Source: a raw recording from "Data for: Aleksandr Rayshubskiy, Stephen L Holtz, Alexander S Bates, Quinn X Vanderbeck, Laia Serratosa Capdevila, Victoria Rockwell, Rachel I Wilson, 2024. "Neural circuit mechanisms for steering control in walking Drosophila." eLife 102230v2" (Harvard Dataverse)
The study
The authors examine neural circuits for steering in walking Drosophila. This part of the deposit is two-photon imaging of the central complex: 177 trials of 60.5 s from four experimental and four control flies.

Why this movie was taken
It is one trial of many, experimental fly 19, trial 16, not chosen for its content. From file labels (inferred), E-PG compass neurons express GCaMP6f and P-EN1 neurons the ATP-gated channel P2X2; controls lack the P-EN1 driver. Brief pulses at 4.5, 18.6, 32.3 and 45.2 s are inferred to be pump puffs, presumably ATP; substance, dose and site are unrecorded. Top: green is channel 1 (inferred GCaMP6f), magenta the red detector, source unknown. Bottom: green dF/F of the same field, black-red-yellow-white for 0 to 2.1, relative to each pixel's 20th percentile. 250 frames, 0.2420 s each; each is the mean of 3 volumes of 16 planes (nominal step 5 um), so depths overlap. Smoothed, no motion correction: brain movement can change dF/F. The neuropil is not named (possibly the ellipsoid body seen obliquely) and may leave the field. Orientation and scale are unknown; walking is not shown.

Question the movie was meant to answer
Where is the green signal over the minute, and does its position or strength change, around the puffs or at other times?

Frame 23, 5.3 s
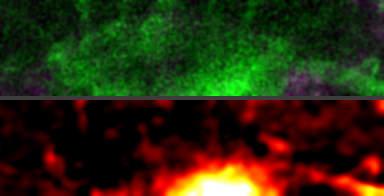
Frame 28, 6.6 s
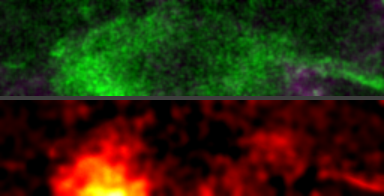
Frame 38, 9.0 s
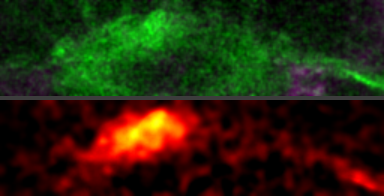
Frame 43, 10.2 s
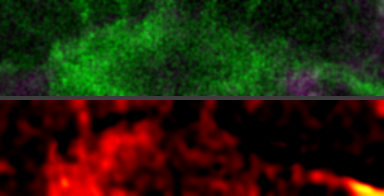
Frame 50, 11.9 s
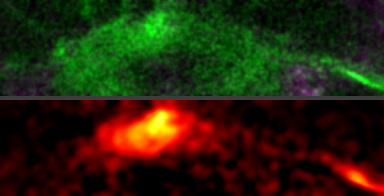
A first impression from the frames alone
Four puffs send the E-PG bump to nearly the same place, from different starting arcs and by different routes. Frames: strong bundle-side GCaMP appears at 4.9-5.3, 19.0-19.4, 32.6-32.8 and 46.2-46.7 s. The pre-puff bump lay in or beside the opposite arc (puffs 1, 3, 4) or was centred on the first side (puff 2). A pure velocity push should add a similar displacement to each starting heading; a shared destination looks more like a position command. Inference: a fixed group of ATP-activated P-EN1 cells could set the destination. A puff-evoked turn ending at one heading remains possible because walking is not shown.

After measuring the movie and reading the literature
ATP puffs send fly compass bump to one spot
In one fly, all 11 chemical puffs that could be followed were succeeded by the brain's compass signal at nearly the same place on its ring, a regularity the authors had already noticed and used when planning their puffs.

What could not be tested comes first: walking, P-EN1 activity and pipette position are not in these movies, and the one no-puff trial of this fly was unusable. The common landing is seen; its cause is inferred.

A fly's heading is held as a patch of activity, the bump, on a ring of E-PG neurons, and P-EN1 neurons normally rotate it as the fly turns. A puff acting as a turn signal should add a similar displacement from any start; one exciting a fixed group of P-EN1 cells strongly should bring the bump to one place.

In trial 16, 4 of 4 puffs found the bump at 116, 243, 36 and 168 degrees and left it at 303, 299, 310 and 296. In two more trials of the same fly 7 of 7 complete puffs landed at 292-326 degrees. Over 11 of 11 puffs the landing resultant is 0.98 and no random draw matched it; the shift gives 0.56, as expected if landing ignores the start (0.58 after shuffling). Frame registration changes nothing material.

Several results limit this. The ring is cut at the landing site. In trial 16 alone, lowering the ring centre or dropping the bottom rows raises shift agreement to 0.70-0.87, although landing stays above 0.99. Starts in the other two trials are clustered, so shift is fairly consistent there too (0.75 against 0.97). One puff began almost at the landing place. Across all 11 puffs landing beats shift in all six geometries, so position remains the better description.

The control without the P-EN1 driver shows no net response to 8 puffs. In a second experimental fly one region brightens after 5 of 5 puffs, but no bump is seen elsewhere beforehand, so displacement is shown in one fly only.

The likeliest cause is that the pipette excites the same P-EN1 cells each time. A turn remains possible, most of all at puff 4, where the bump sweeps through left and bottom. But 10 of 11 puffs arrive by 0.37 s, and the paper reports compensatory turns 1.0-1.5 s after the jump. Movement, averaging or cropping could alter the exact angle or hide a route, but registration and the control argue that they did not make the landing.

The finding is in print. The source paper's Methods say the bump tended to jump to the same location in every trial, and that puffs were timed by hand for large jumps, which also explains the mostly distant starts. Jumps to a directly stimulated ring position are described too. What is left is a number for one fly, and varied routes in single events that establish nothing new.

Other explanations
1. Constant displacement from a velocity push: about 5%. For: 8 of 11 shifts lie between +56 and +147 deg, and shift agreement reaches 0.87 in trial 16 with the bottom rows dropped. Against: landing agreement is higher in every setting; one shift is 4 deg and another -86 deg.
2. Puff-evoked turn ending at one heading: about 10%. For: puff 4 sweeps through left and bottom over about 1 s. Against: 10 of 11 complete puffs arrive by 0.37 s; puffs 1 and 3 look like replacement, although 0.24 s averaging could make a fast sweep look like that; the paper puts the compensatory turn 1.0-1.5 s after the jump. Untested without walking.
3. Brain movement or display: about 2%. Against: registration leaves the landing unchanged, and puffs 3 and 4 land there with about 1 px of motion or less. Averaging and cropping can hide routes and bias the exact angle, but would not tie the signal to puffs.
4. The bump favours that place anyway: about 2%. For: it visits spontaneously, e.g. 29.5-30.5 s. Against: that sector averages 0.93 dF/F in the 3 s after puffs and 0.20 otherwise.
5. Manual timing for large jumps selects starts far from the landing. It adds to the contrast but does not create a common landing.

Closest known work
Nearest: PMC12279373 (opened at passages): same experiment and the same statement of a common landing. Left as new: only numbers for one fly. It cites Green et al. 2019 for PEN1-evoked bump jumps and the procedure; that paper was not found in the open set, so whether it reports a fixed landing is untested. PMC9286743 (opened at passages): models and describes Kim et al. 2017, where local optogenetic stimulation makes the bump jump to the stimulated place, with smooth shifts for short distances and jumps for long; same logic, different cells stimulated. PMC10881397 (opened at passages): ATP/P2X2 in the bridge, but in PFL2 cells. PMC10881393 (opened at passages): the search words found nothing relevant. PMC5440168 (abstract opening only, not opened): cells encoding heading and angular velocity.

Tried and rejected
Fly 19 trial 11 as a no-puff baseline: unusable bands. Motion as the cause: registration changes nothing material. Constant shift: less consistent than landing in all six geometries, but not rejected outright in trial 16 alone. Earlier version called fly 22 'already active before'; quantified, its pre-puff signal is 0.06-0.38 dF/F and rises after 5 of 5 puffs, but a moving bump is not seen. Control and fly 22 were measured by region, not ring phase. Not possible here: full-volume phase, aligned walking, varied puff sites, a second control fly (all 5 openings used). Seven literature searches found no earlier open paper plotting landing against start.

